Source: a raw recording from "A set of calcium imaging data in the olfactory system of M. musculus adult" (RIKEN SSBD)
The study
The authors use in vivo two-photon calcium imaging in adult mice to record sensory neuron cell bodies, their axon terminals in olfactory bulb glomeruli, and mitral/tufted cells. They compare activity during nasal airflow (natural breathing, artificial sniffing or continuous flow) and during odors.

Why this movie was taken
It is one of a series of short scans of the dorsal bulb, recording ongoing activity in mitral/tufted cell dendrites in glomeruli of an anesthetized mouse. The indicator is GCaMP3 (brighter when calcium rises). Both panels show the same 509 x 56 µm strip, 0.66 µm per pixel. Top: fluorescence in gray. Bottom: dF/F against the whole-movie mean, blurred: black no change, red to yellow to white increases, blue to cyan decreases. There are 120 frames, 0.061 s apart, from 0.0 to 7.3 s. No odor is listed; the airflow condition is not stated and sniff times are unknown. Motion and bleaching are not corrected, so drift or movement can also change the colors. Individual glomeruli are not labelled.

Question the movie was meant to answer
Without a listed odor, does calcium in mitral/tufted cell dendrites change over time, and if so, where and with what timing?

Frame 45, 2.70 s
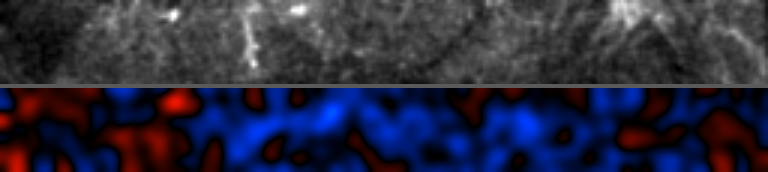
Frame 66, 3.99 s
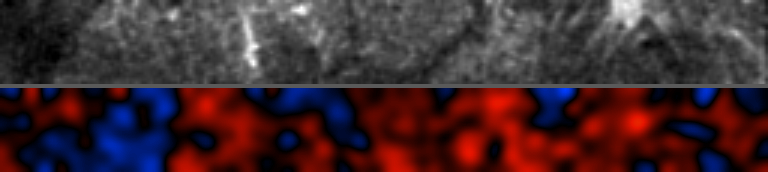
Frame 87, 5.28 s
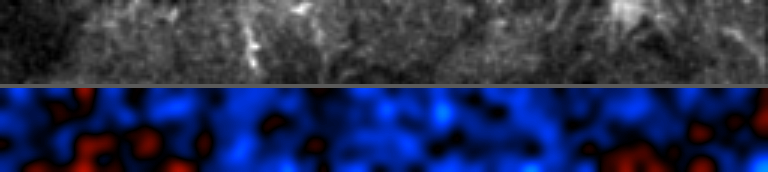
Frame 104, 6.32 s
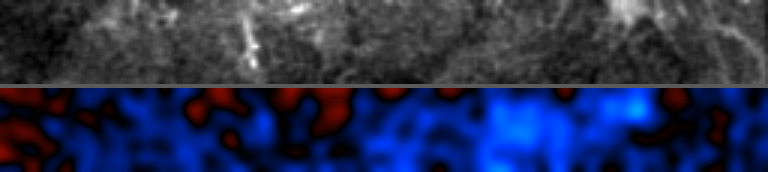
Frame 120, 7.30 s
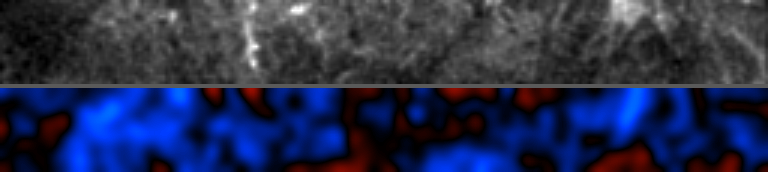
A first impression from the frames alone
One glomerulus-sized territory cycles out of step with its neighbours, with a sharp border. Seen: at 1.66, 4.54 and 4.97 s GCaMP3 in this roughly 75 µm territory is above its movie mean while the neuropil beyond the bright spot is low. At 3.99 s the relation reverses, and at 6.44 and 7.30 s the territory again differs from the centre. The change of sign falls at nearly the same place each time, and earlier notes put the offset at about 80 to 90 ms, a quarter of the 0.37 s cycle. Established: each glomerulus pools axons from one receptor type, and mitral/tufted cells can prefer different sniff phases. Inference: without odor, this glomerulus may have its own airflow phase, set by earlier receptor drive or by local inhibition that shapes when its tufts depolarize. Line-scan delay is an unlikely cause, because it cannot exceed one 61 ms frame. Because the rhythm is steady, a long lag would look like a short lead, and axial movement across a tissue border is not excluded.

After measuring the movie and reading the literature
Neighboring smell-map patches pulse out of step
With no odor listed, one patch of the mouse olfactory bulb about the size of a smell-processing unit brightens and dims 2.7 times per second, about a quarter-cycle out of step with the tissue touching it (same direction in 19 of 19 cycles, one patch in one movie), and the study this movie probably comes from appears to be about this effect.

Some tests cannot be run here: there is no breathing trace, odor map or calcium-insensitive channel. Airflow as the driver, the patch being one glomerulus, and the cause of its phase are therefore inferred.

Each olfactory bulb glomerulus collects axons from one receptor type and passes their signal to its own mitral and tufted cells. Does one glomerulus-sized patch really cycle out of step with the tissue touching it?

In this movie, yes. The strip carries a narrow 2.74 Hz rhythm, a plausible breathing rate under anesthesia. The left patch and its neighbor both oscillate by about 7%, but 80° apart (CI 69-92, about 81 ms), with the same sign in 19 of 19 cycles. A shared rhythm plus noise never gave more than 12° for this pair, or 26° for the best pair anywhere on the strip. Phase is flat across the patch and switches within 4-10 µm; a step fits far better than a ramp. The full-field movie shows a faint boundary there. Four of the six named frames show the opposition; at 6.44 s both sides are up and at 7.30 s both are down.

Scan delay runs down the strip, not across it, and the step survives on matched rows. Lateral motion at the rhythm is about 0.05 µm and removing it changes nothing. Display averaging and smoothing could only soften the step. Axial movement remains a small risk: image texture outside the patch does vary at the rhythm. Against it, one rigid movement would make regions brighten together or oppositely, whereas the patch is a quarter-cycle away, and its own texture barely changes.

Repetition is limited. Movie 37 has a similar contrast on its lower rows (18 of 20 cycles), but its upper rows fail the test. Movie 19 has a strong rhythm with differences of only 20-31°. So large steps occur in some strips, not all. Other parts of the main strip also differ by smaller offsets.

The best reading is that neighboring mitral/tufted tufts follow a common rhythm, probably airflow, at their own phases. Whether the patch leads by about 80 ms or lags by about 285 ms cannot be told, and receptor drive versus inhibition is untested.

This is very probably the subject of the source study, Iwata, Kiyonari and Imai (Neuron 2017; reference), which I know by title and a remembered abstract but could not open. The nearest paper I opened, PMC7378796, already reports diverging sniff phases without a test odor. What is left is the abruptness of one border.

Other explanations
(1) Line-scan delay, <1%. Visible as a downward gradient (1.1-2.4 ms per row, 31-68 ms per frame), but the step is horizontal and survives on matched rows.

(2) Lateral motion, <2%. At 2.74 Hz 0.05 µm in x and 0.014 µm in y; regression leaves the phases at 124° and 42°. Against me: 17-27% of x-shift variance lies at the rhythm in all three strips, so small motion or a calcium effect on the shift estimate is present.

(3) Axial motion or blood volume, about 5%. Against me: texture contrast also varies at the rhythm in the adjoining patch (5.1%, 5.2x background), on the right (3.3%, 14.8x) and overall (17.5x); uneven calcium or slight focus change could do this, and they cannot be separated. Against this rival: inside the territory the texture change is near background (1.5x); one rigid axial motion gives only 0° or 180° contrasts, whereas the territory is almost purely in quadrature to its neighbor (0.6% in phase, 6.9% quadrature) with 99.5% of pixels of one sign. The bright border spot shows only 0.9% and is barely clipped (0.7% of its pixels; my first report wrongly called it near the ceiling), but it straddles both phases, so it is a weak control.

(4) Noise or choice of best pair, <0.1%.

(5) Kinetic filtering of one shared signal, about 3%: similar amplitudes argue against it.

(6) Real phase border, but two glomeruli in phase or a patch of tufts rather than one glomerulus, about 12%.

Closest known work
Nearest opened: PMC7378796 (passages). Same: respiration-locked activity without a test odor, preferred phases measured per OSN glomerulus and diverging among projection neurons. Differs: GCaMP6f, sniff recorded, pooled phase histograms. Left over here: a spatial border between touching M/T dendrite patches, seen once clearly.

Iwata et al. 2017 Neuron (no PMC id found, not opened): probable source; same preparation and, as recalled, the same claim.

PMC13116878 (opened): glomerulus-specific basal activity, partly airflow-driven; mean level, not phase.

PMC6597857 (passages): inhalation-linked M/T dynamics; clean-air responses rare (9.5% of superficial tufted cells, 0 of 89 mitral cells), which is against a universal effect at slow single inhalations.

PMC3610170 (passages): sniff-locked M/T odor responses; odor-evoked.

PMC6397951 (not opened; abstract only): glomerulus-specific odor onset latencies in juxtaglomerular cells.

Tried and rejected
Registration and lateral-shift regression: no effect on phase. Row-time delay: wrong axis. Lead versus lag by cross-correlation and period jitter: undecidable. Smooth phase ramp: rejected against a step. Focus proxy by texture contrast: modulated outside the territory, so axial movement is not excluded. Movie 67 as a phase map: 3 frames, too slow. Movies 19 and 37 as repeats of the same field: best match only r 0.46 and 0.53. Dim left corner as control: too noisy (cycle consistency 0.34). Display processing: the strip is averaged and lightly smoothed and the color panel is relative to the movie mean and blurred; these can soften a border or change color, but cannot create a phase step between regions of one image. Ten searches did not return the source paper.

